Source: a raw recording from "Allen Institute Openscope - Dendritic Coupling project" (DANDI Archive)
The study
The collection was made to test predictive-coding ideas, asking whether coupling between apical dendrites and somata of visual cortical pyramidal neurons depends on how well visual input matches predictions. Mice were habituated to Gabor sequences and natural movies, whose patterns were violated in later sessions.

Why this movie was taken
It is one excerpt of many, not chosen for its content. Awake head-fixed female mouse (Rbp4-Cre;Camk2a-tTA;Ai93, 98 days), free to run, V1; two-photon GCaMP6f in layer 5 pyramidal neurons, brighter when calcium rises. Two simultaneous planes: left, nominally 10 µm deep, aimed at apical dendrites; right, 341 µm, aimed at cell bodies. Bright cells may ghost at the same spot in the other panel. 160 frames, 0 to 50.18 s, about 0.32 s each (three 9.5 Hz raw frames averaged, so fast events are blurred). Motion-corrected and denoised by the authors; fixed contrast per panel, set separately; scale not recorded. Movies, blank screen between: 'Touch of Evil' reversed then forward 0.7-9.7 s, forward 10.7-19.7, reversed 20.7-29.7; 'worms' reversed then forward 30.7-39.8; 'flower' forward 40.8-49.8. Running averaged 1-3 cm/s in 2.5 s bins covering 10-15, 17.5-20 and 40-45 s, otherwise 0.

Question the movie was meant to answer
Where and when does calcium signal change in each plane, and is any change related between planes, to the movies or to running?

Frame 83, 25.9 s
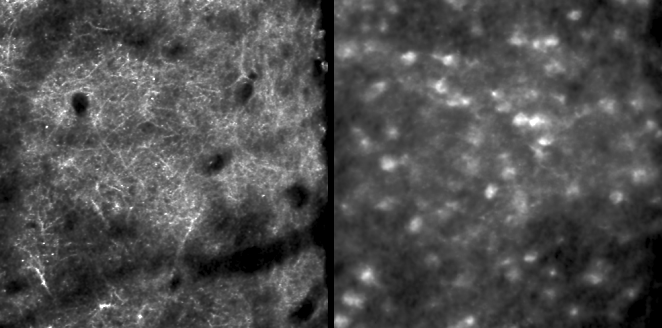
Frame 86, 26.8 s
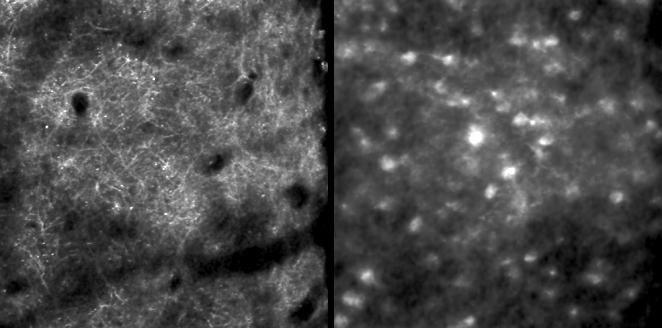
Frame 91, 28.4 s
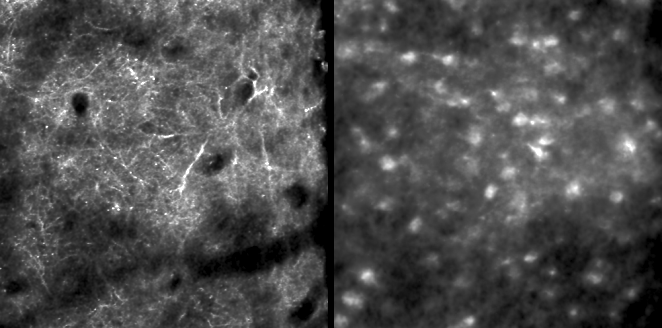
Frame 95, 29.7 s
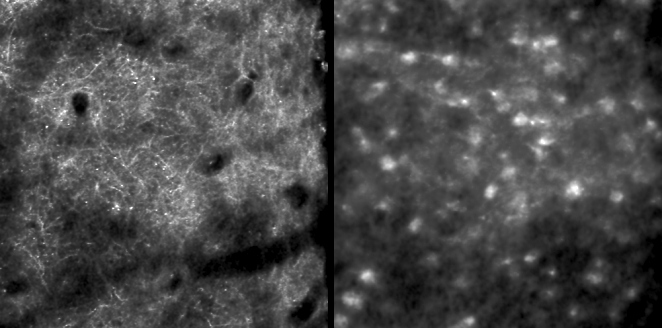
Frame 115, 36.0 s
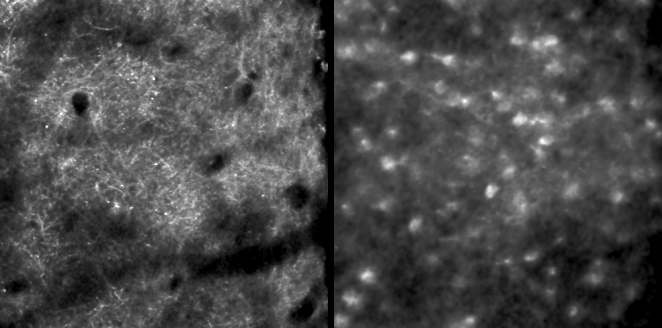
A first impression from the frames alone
Every candidate pair has its superficial branches displaced to the same side of its deep partner, as if apical trunks lean in one direction. Frames: in all five co-active pairings the centre of the lit superficial branches lies to the left of the deep structure; the up-down offset varies. The notes count the lateral offset of single pairs as a weakness. Established: apical trunks run roughly parallel, so a tilt between imaging axis and trunk axis shifts all tufts the same way. Inference: a shared shift would support real soma-tuft pairing and could show which somata should have a visible tuft. The strongly bursting lower-left soma (18.0 s) would have its tuft largely outside the field, whereas the soma firing from 38.5 s and the upper central soma of 26.8 s should have tufts inside the field, so their silent superficial plane would be more informative. Caveats: five pairs chosen by eye, and somata in the right half of a bounded field favour leftward partners.

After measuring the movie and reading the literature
Dendrite tufts share one sideways shift from somata
In one mouse's visual cortex, five of the six matched sets of surface branches lay well to the left of the deep cell body they light up with, and the sixth straight above it in the picture, as expected if roughly parallel dendrite trunks run at a slant to the microscope's axis.

A layer 5 pyramidal neuron sends a trunk to the surface, where it opens into a tuft. If trunks run parallel but not along the microscope's axis, tufts should be shifted the same way from their cell bodies. The decisive test, a z-stack, is not available, so slant as the cause stays inferred.

The co-activity is real in all five named pairs: branches follow the deep partner at r 0.79-0.96, one pair over four events. Four tufts lie 57-95 px left of the soma; the fifth, cut by the field edge, lies straight above; all five are shifted upward. 'All left' alone would occur in 2.4% of random draws, but the offsets cluster far more tightly than chance (38 against 125 px, p=0.0002). Adding a sixth neuron from other sessions keeps this (p=0.0002), and the least favourable measurement of the fifth pair weakens it to p=0.006.

To remove hand-picking I averaged correlations between all deep cells and all superficial pixels as a function of offset, against shuffled positions. This clip peaks at (-72,-24), p=0.003, but without the named pairs it shows nothing (p=0.70). Two other sessions of the same mouse and field point the same way, one alone significant; pooled they peak at (-56,-48), p=0.002, and still do when known neurons are removed (p=0.002). Mirroring abolishes the peak and a planted shift is recovered.

The strongest evidence is identity. A tuft outlined in one session picks its own soma as best of 60 in another in 4 of 6 testable cases: one neuron in both other sessions, two in one each. One case ranks third during joint activity, and one fails outright (r -0.11). Two named pairs could not be tested on another day. So three of six neurons are firmly paired across days.

Crosstalk sits at zero offset and was masked. Averaging and denoising cannot make a common sideways offset; displaced scan fields or separate motion correction of the planes can, and are not excluded. Relative plane registration moved about 28 px between 84 and 98 days, so the offset partly depends on the session.

Tight soma-tuft coupling in V1 layer 5 is published with z-stack tracing (PMC6974354), and the lean is expected geometry. What is left is practical: a shared offset, measured from activity in one mouse, can support pairing in open data. It cannot assign every cell: only 7 of 27 in-field somata in this clip show a response at the predicted spot. The two 'silent-tuft' candidates are thus ordinary members of a majority, not evidence of decoupling. Two other mice gave no significant shift.

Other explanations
1. Field edges favour left partners. Right for 'left' alone (2.4-3.5% by chance). Does not give the clustering or a peak against an edge-preserving shuffle, nor the same branches on another day. About 5%.
2. Two-plane crosstalk. Ghosts exist but sit at zero offset (peak 0,4 in the 95 d movie) and were masked within 24 px; the deep spot (202,150) lies on A's branch and looks like one. Under 2%.
3. Chance network co-activity. Circular time shifts: 0 of 69 reach the observed peak in each of three sessions; cross-day identity also argues against. It does contaminate single events (40 s; D at 95 d, where two unrelated ROIs match as well). About 5%.
4. Displaced scan fields, including separate motion-correction templates for the two planes. Not excluded. Shadow patterns align best at 0 to -8 px, but the optimum is flat (r 0.50 vs 0.49 at zero in this clip) and could reflect crosstalk or vignetting. About 20%.
5. Bent trunks or lopsided tufts. They explain scatter, not the shared mean. About 5%.
Processing: three-frame averaging hides sub-0.3 s timing and makes co-activity look tighter; denoising and contrast clipping change visible extent. None would create one sideways offset between panels. Excerpting limits events (50 s of about 65 min) and hence tests per neuron. Rotation or mirroring of the picture means 'left' has no anatomical name.

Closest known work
Nearest: PMC6974354 (Francioni et al. 2019; opened in passages): mouse V1 L5 neurons, two planes 170 µm apart, each neuron traced in a z-stack; tuft branches of one neuron correlate at about 0.92. Same: tuft-wide events coupled to the rest of the cell. Differs: pairs fixed by anatomy one neuron at a time; the passages read do not use a shared lateral offset. Left as new: that a common offset can be measured from activity alone in this dataset's dense two-plane fields, in one mouse.
PMC10192216 (opened): same programme and Cre line, ROIs tracked over days, no pairing.
PMC10860604 (opened): same.
PMC13537764 (opened in passages): tuft and soma populations; no pairing by offset in passages read.
PMC11640578 (not opened; abstract opening): dual-plane three-photon imaging; pairing not checked.
That an oblique imaging axis shifts parallel processes sideways is established geometry.

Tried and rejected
Half-plane contrasts are weak: left-right p=0.15 in this clip, 0.25 at 95 d, 0.045 at 84 d, 0.018 pooled; up-down pooled p=0.10. This clip without named pairs: null, p=0.70, and p=0.17-0.18 at (-72,-40); 84 d alone without them: p=0.18. Matched-ROI map similarity beats permutation in all three session pairs (p 0.0002-0.0016), but only 3 of 24, 1 of 28 and 3 of 31 matched somata are rank 1, and main against 84 d is not above chance by that count (p=0.41). Response at the predicted spot over 5%: 25%, 35%, 13% of in-field events against 12%, 24%, 2% at rotated spots: right direction, not tested for significance. Other mice: (-84,20) p=0.07; none, p=0.52. rec_15985681: left panel duplicates the deep plane (r 0.78). Soma (161,185) as a pair: rank 4 of 60, contaminated by B.

